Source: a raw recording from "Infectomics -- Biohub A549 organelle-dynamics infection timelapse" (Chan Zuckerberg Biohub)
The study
A549 human lung adenocarcinoma cells carrying a fluorescent organelle reporter were filmed live on Mantis, a combined label-free and light-sheet microscope, under three conditions: uninfected, dengue virus (MOI 5) and Zika virus (MOI 5). The collection records organelles over time with and without infection.

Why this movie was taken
It is one of 12 uninfected control fields (no virus or vehicle added); nobody chose it for what it shows. Top panel: green, SEC61B (endoplasmic reticulum); magenta, mCherry viral infection sensor. From general knowledge, not the record, such sensors are anchored in the endoplasmic reticulum and move into the nucleus when cut by the viral protease. Bottom panel: label-free phase of the same field, one plane. There are 50 frames, 30 min apart, from 4 to 28.5 h after the plate's other wells were infected (taking the archive's 'hours post perturbation' as the first frame); 0.170 µm per pixel. Fluorescence is a projection that may not span the whole cell depth, shown with gamma 0.7; the brightest parts can saturate. Bleaching, drift and focus are not corrected. Fields of one well may overlap.

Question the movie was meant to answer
Without virus, how do the cells, their endoplasmic reticulum and the sensor signal look over about a day, and what, if anything, changes?

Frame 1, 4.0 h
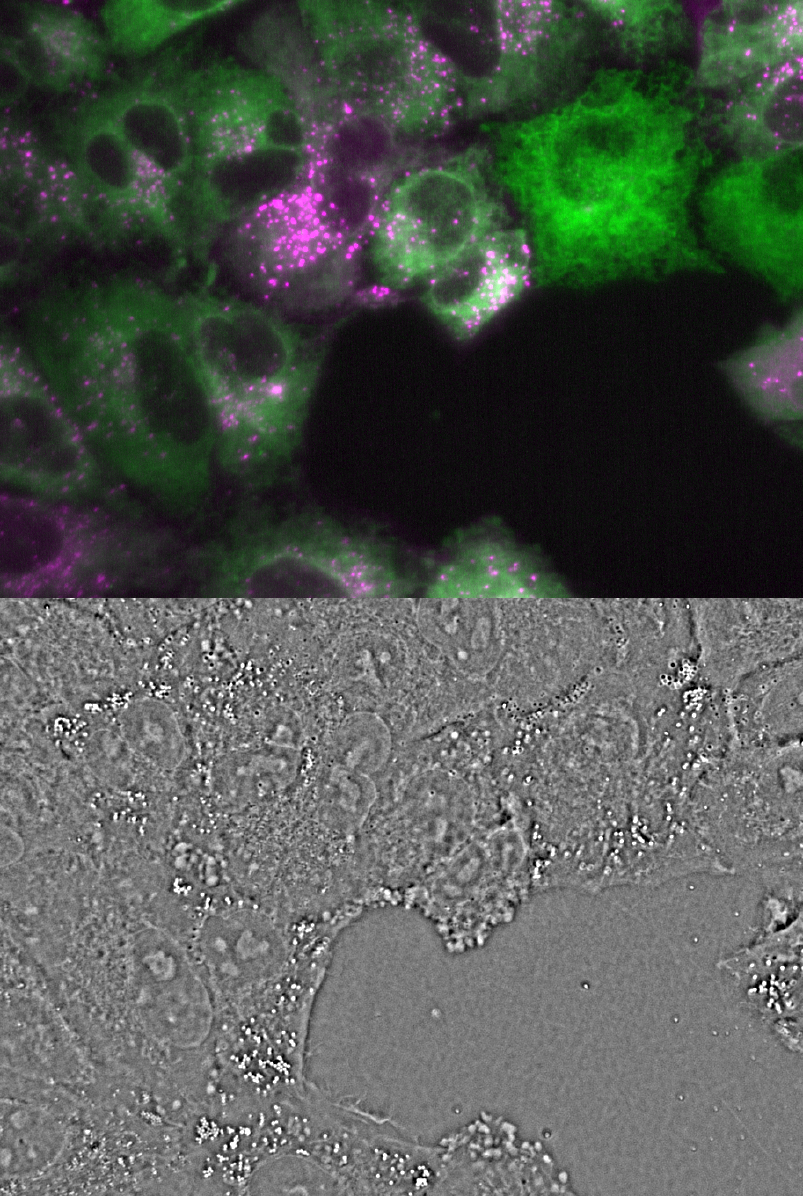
A549 cells, a line from alveolar-type lung epithelium, grow here as a nearly continuous sheet bordering a patch of bare substrate. SEC61B is a subunit of the channel that passes new proteins into the endoplasmic reticulum (ER), so it maps the ER from the nuclear envelope to the cell edge. Flaviviruses such as dengue and Zika remodel this membrane for replication, and their protease would probably release the sensor into nuclei. This uninfected field shows what the ER and sensor do without that challenge.

The cells look intact and attached: phase shows smooth nuclear outlines and prominent nucleoli, as expected of cells actively making ribosomes. SEC61B fills the cytoplasm, resolves into a fine network in the brightest cell and rims several nuclei; its level varies widely between neighbours, probably from uneven reporter expression. The sensor lies mostly in cytoplasmic puncta, densest in one cell near the gap, and most nuclei are dark, consistent with uncut sensor. Those puncta are probably mCherry accumulated in lysosomes, where it resists degradation, though aggregates are possible. Refractile granules in phase could be lipid droplets, lysosomes or lamellar bodies. Cells bordering the gap have a free edge into which they could spread, but one frame cannot show migration.

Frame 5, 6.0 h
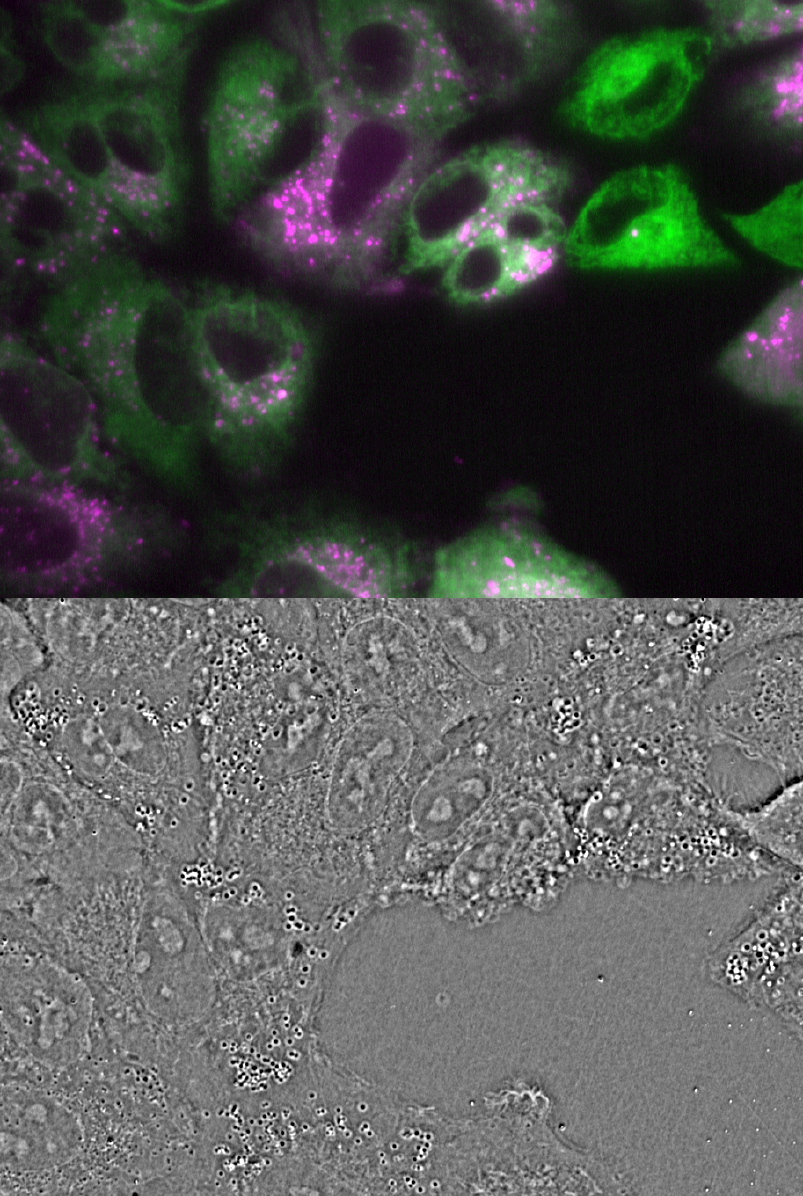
The brightest SEC61B cell has divided, so this sheet is still proliferating. By 4.5 h it had rounded up, leaving thin retraction fibres, and its ER formed layered shells around a central zone largely free of SEC61B, where the chromosomes and spindle probably lay. Mitotic kinases typically loosen adhesions and drive ER away from chromosomes; here the membrane stayed continuous-looking and was shared between two similarly bright daughters by 5.0 h. ER then outlined both nuclei, consistent with nuclear envelopes rebuilding from ER membrane. By 6.0 h the daughters had flattened, and the lower one, spread along the gap edge, shows nucleoli again. Rounding to two daughters took under an hour.

The bare area in view shrinks by about a tenth, and the cell below the gap now pushes out a ruffled protrusion, probably actin-driven. Beside the lower daughter, another bright SEC61B cell that was flat at 5.5 h has begun to pull in its margin by 6.0 h, leaving thin fibres behind. The sensor stays mainly punctate; a faint nuclear haze in the most punctate cell, already present at 4 h, is virus-free background. Sharper nuclei and darkened granules elsewhere partly reflect a focus shift.

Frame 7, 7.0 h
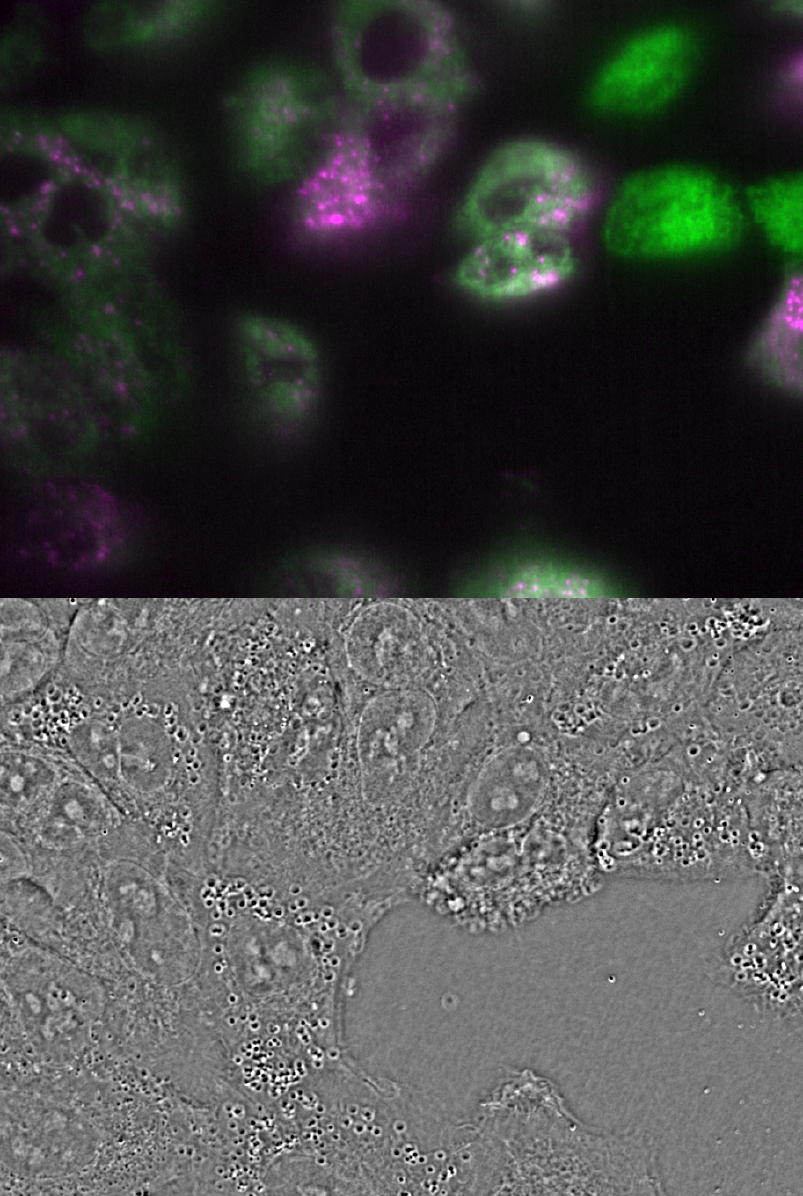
The sheet stays intact and largely stable, and the apparent loss of ER at 7.0 h is not ER breakdown. Phase still shows attached, flat cells with smooth nuclei and prominent nucleoli, while SEC61B dims, blurs and narrows across the whole field in a single frame. Fluorescence has most likely shifted toward the upper parts of the cells, so thin peripheral ER drops out and ER over the nucleus fills in, notably in both bright daughters. The sensor's fainter signal is therefore no evidence of turnover, and no clear nuclear accumulation appears.

The granular cell at the gap edge still shows ER and puncta well, so it is probably thicker than its neighbours; its two dark nuclear profiles at 6.0 h suggest two nuclei or one lobed nucleus. It looks more compact in phase, perhaps contracting. Beside the lower daughter, the bright SEC61B cell that began withdrawing at 6.0 h is thick and rounded with retraction fibres at 6.5 h and flat again by 7.0 h, spreading back over the cleft. This brief rounding is the pattern of a mitosis, so it probably divided, but most of it lies out of view and no furrow is seen. The main gap barely closes, even though the cell below it keeps its ruffle.

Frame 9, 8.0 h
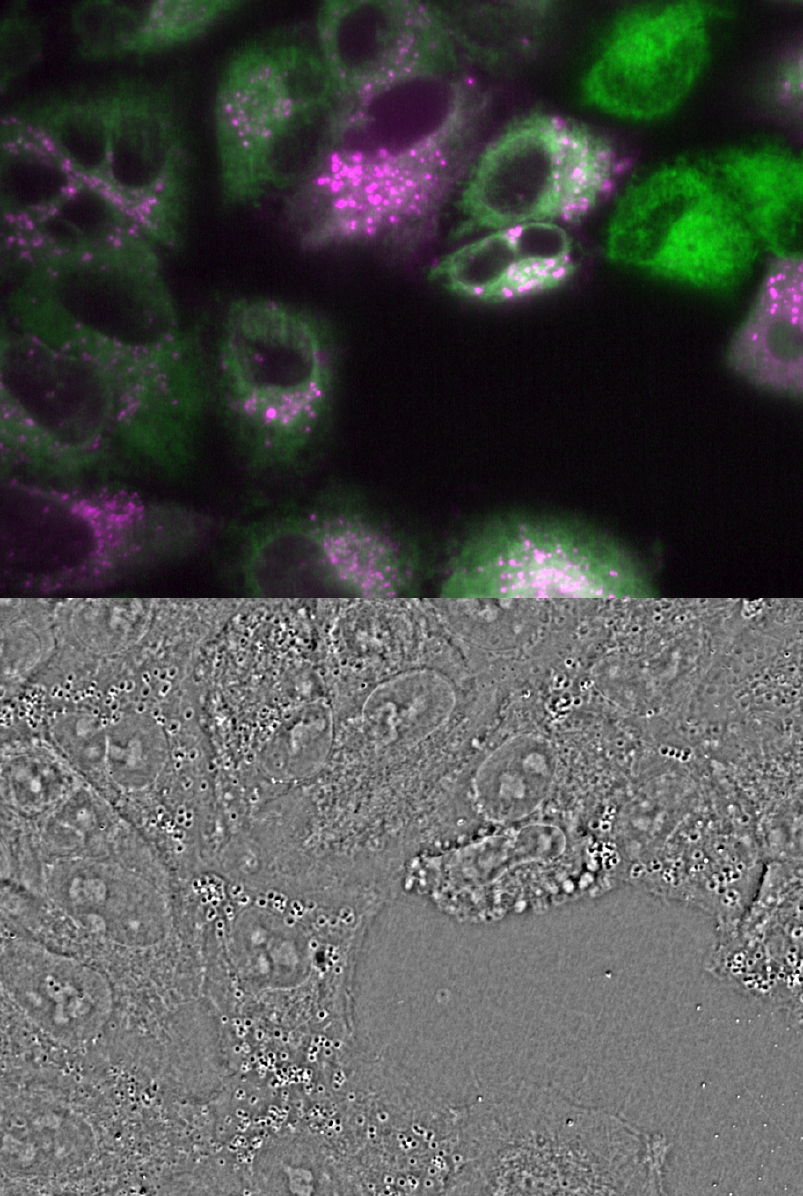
The ER has kept its normal architecture: within an hour SEC61B again outlines dark nuclei and extends toward cell edges across the field, in step with sharper sensor puncta. A simultaneous return in every cell supports the earlier reading of a focus shift, not rebuilding of ER. The lower bright daughter again shows a nuclear shadow beside a dense ER mass, so nothing suggests its division failed.

The granular cell at the gap edge has two ER-rimmed nuclear profiles, with sensor puncta in the cleft between them. This favours two nuclei, perhaps from failed cytokinesis before filming, though a deeply lobed nucleus is still possible. Its margin is lined with rounded refractile bodies, perhaps vesicles or small blebs, but it remains attached.

Below the gap, the ruffle shifts along the cell edge and shrinks while the front falls back slightly, so this protrusion was exploratory and gained no lasting ground. The sensor remains mostly punctate beside nuclei, with the faint nuclear haze still present in the most punctate cell.

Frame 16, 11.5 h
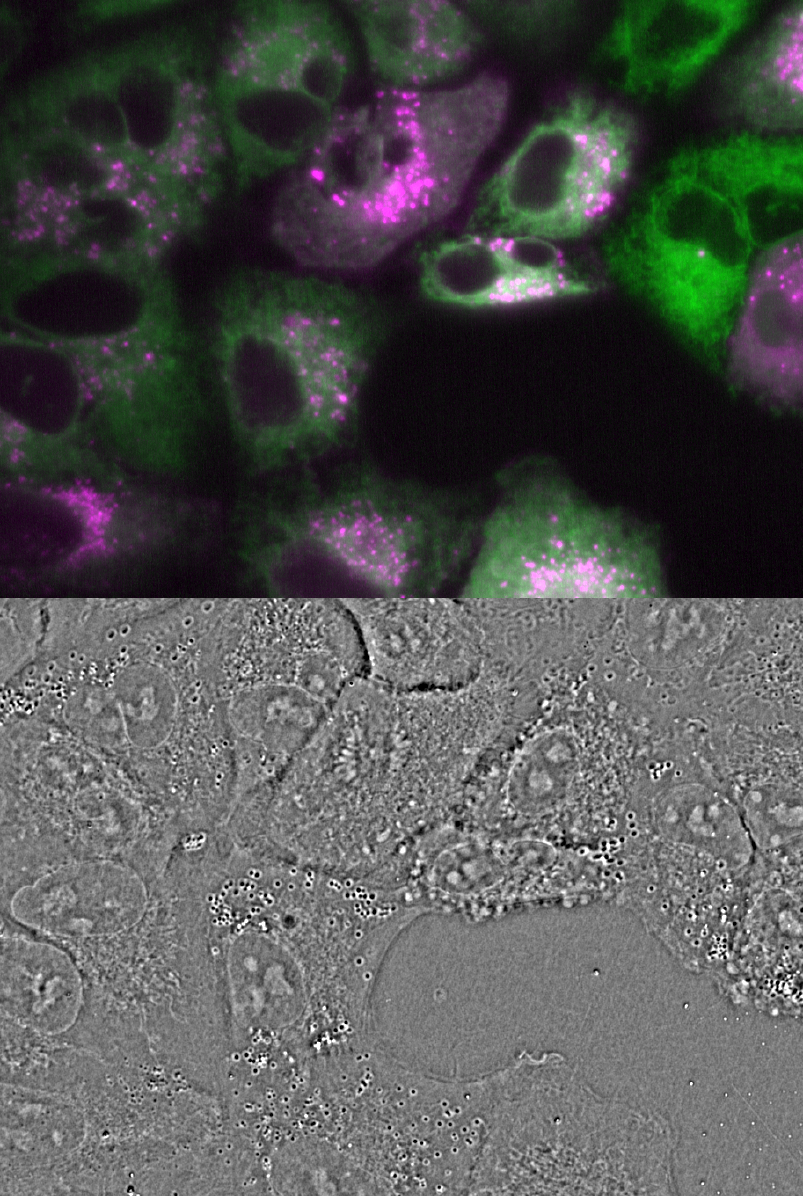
Two divisions mark this interval, so proliferation continues without virus. The cell just above the most sensor-rich cell rounded by 8.5 h with a dense chromosome mass in phase, had two dark, ER-free areas at its opposite ends at 9.0 h, and was two cells by 9.5 h.

The most sensor-rich cell has now entered mitosis too. Its smooth nucleus persisted through 11.0 h; by 11.5 h the nuclear outline and nucleoli are gone, and phase shows two facing bands of rod-like bodies with a clear zone between them, most likely sister chromosomes separating in anaphase. SEC61B and sensor membrane lie between the bands, while two dark pockets coincide with the chromosome sets, which probably still exclude membrane. Mitotic kinases typically disassemble the lamina and nuclear pores, so such mixing puts sensor in the former nuclear area but needs no viral protease. The cell has drawn in to a sharp-edged polygon but has not yet rounded fully.

Around the gap, spreading now gains ground: the cell below extends a ruffled, ER-containing front several micrometres inward, and the cell to its left and the lower bright daughter spread too, narrowing the gap by roughly a quarter. The granular cell keeps two ER-rimmed profiles throughout, both with nucleoli, and stays attached despite its beaded margin. Interphase nuclei elsewhere show no sensor accumulation.

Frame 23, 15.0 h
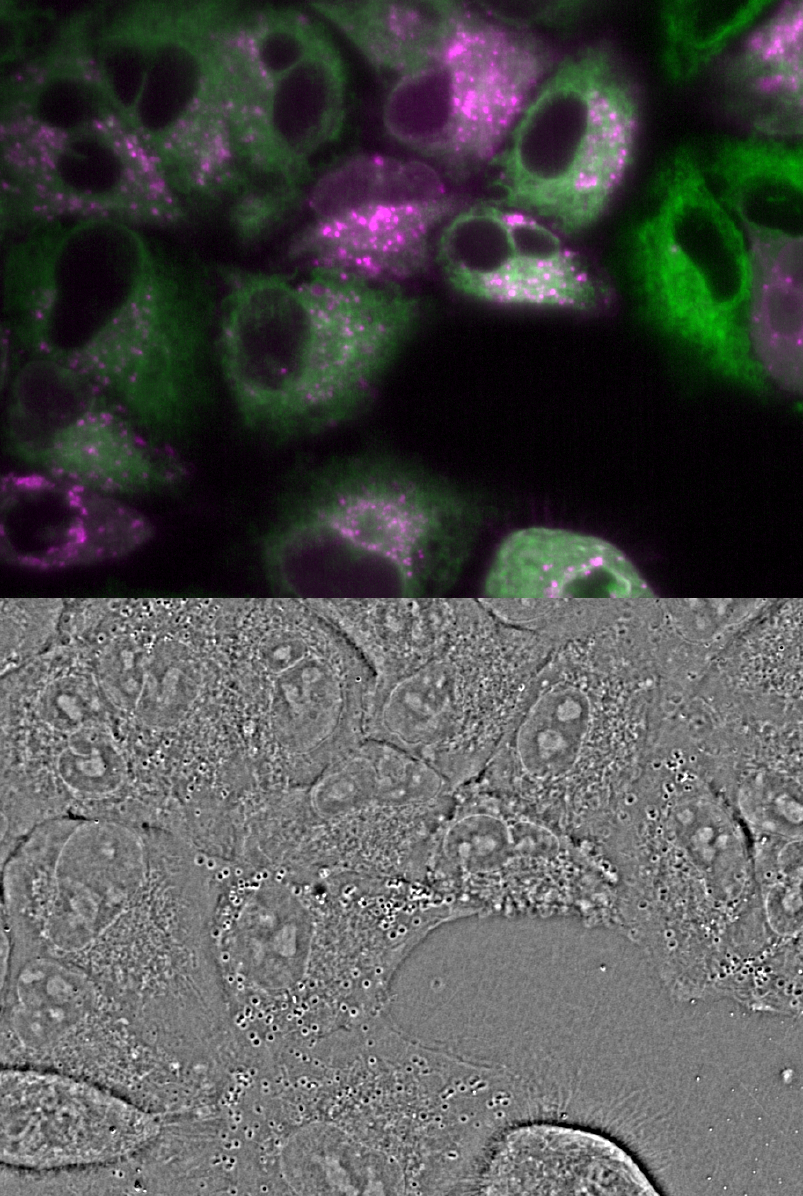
The sheet is in active turnover through division, and this now undoes some of the spreading into the gap. The sensor-rich cell was already in cytokinesis by 12.0 h, with two rounded daughters joined by a narrow waist, so probable anaphase to a deep furrow took at most about half an hour. Puncta went to both daughters, as expected if lysosomes are split between them. By 12.5 h nuclei had re-formed and largely excluded puncta, supporting mitotic mixing rather than viral cleavage. By 15.0 h the daughters are flat and have nucleoli. Both keep a diffuse nuclear haze, about as bright as their mother's nucleus before mitosis, so division has not clearly added to it.

A cell at the field's left edge also rounded, with a thick margin and displaced ER at 12.5 h, and was two small bodies across a cleft at 13.0 h; the daughter in view soon spreads and regains a nucleolated nucleus.

Below the gap, the ruffling cell stayed spread through 14.5 h, then rounded by 15.0 h, leaving retraction fibres and reopening some of its gain. Its thick margin and the dark zone within its ER suggest mitotic entry, as does the thickened cell at lower left. The granular cell remains undivided.

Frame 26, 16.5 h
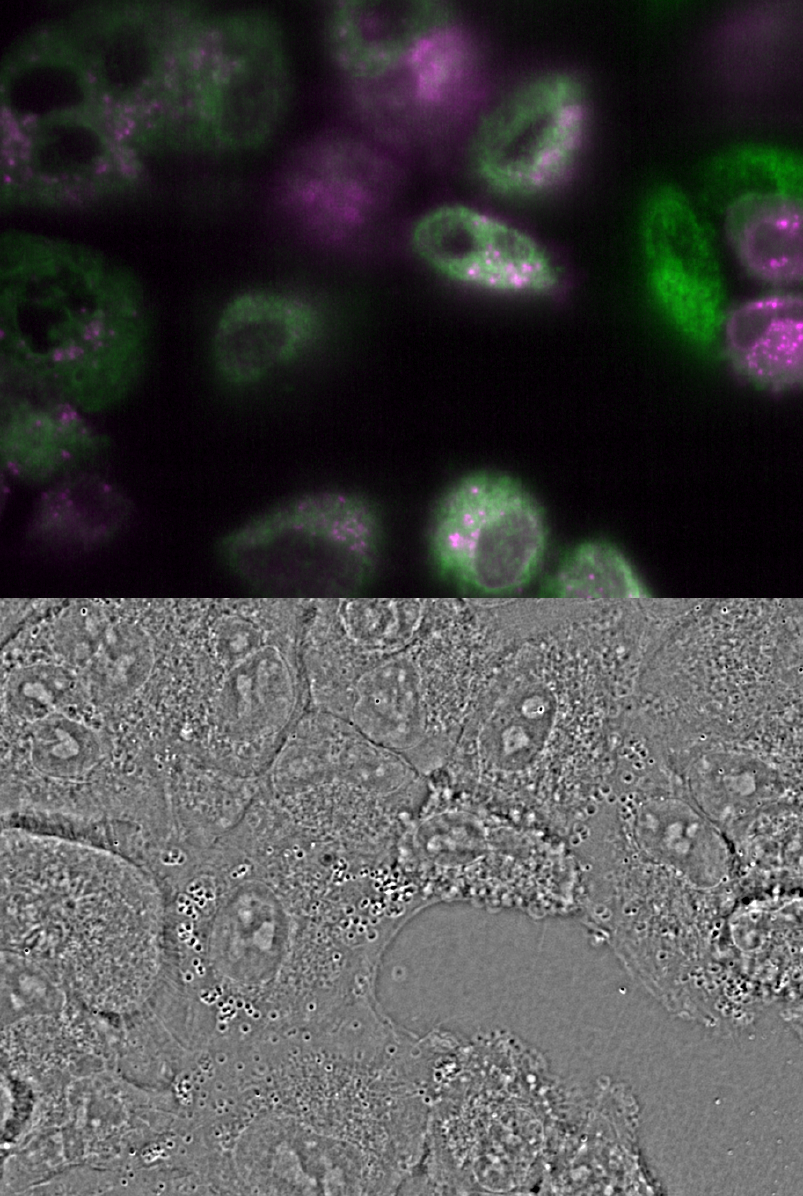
The sheet is dividing in a burst. Both suspected mitotic entries are confirmed: the rounded cell below the gap is furrowed at 15.5 h and two daughters by 16.0 h, with ER already rimming their nuclei, and the thickened lower-left cell also yields two. A sensor-bearing cell at the right edge rounds and splits into two between 15.5 and 16.0 h.

By 16.5 h the daughters below the gap are re-spreading with rough, bleb-like margins, probably while cortical tension relaxes and adhesions rebuild, and they recover the ground lost to rounding. In one, a dense clump of sensor beside the new nucleus at 16.0 h looks more dispersed by 16.5 h.

The large cell at the left edge has now lost its nuclear outline and nucleoli, gained a sharp margin and shows rod-like central bodies, probably prometaphase chromosomes. The binucleate cell stays undivided. Dimmer peripheral ER and hazier nuclei across the field again reflect focus, not ER loss or sensor cleavage.

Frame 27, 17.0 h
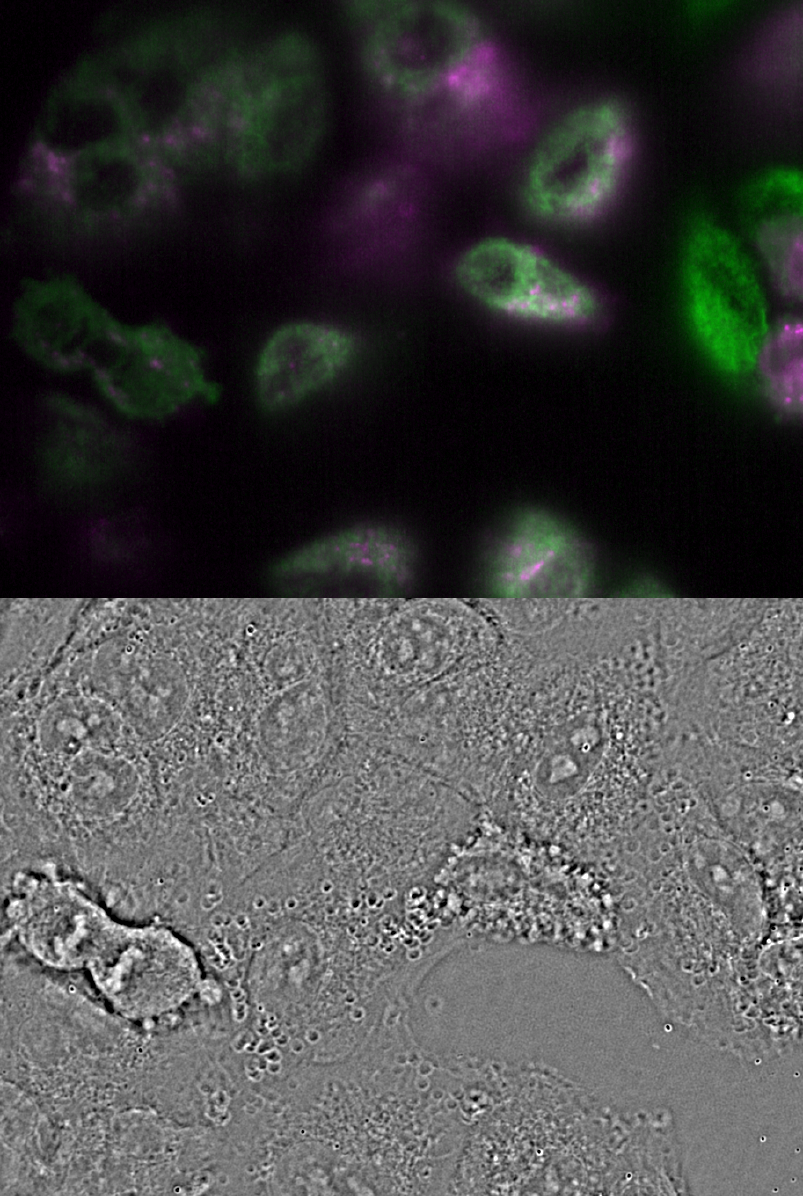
The large left-edge cell has passed from probable prometaphase into cytokinesis within half an hour, confirming that it was in mitosis. Phase shows a dense chromosome mass in each of two lobes joined by a waist, so the sister sets have separated and an actomyosin ring is probably cutting between them. SEC61B passes to both lobes but leaves dark areas near the chromosomes, suggesting nuclear envelopes are not yet complete. Small blebs at the outer ends probably relieve cortical pressure as the furrow tightens.

Below the gap, the new daughters flatten, lose much of their rough margin and close the cleft between them, as adhesions probably rebuild. In one, sensor puncta give way to a bright streak beside the nucleus, perhaps aligned or moving vesicles. The whole field shifted together, so the gap's displacement is not migration; its width barely changes. The granular cell remains undivided.

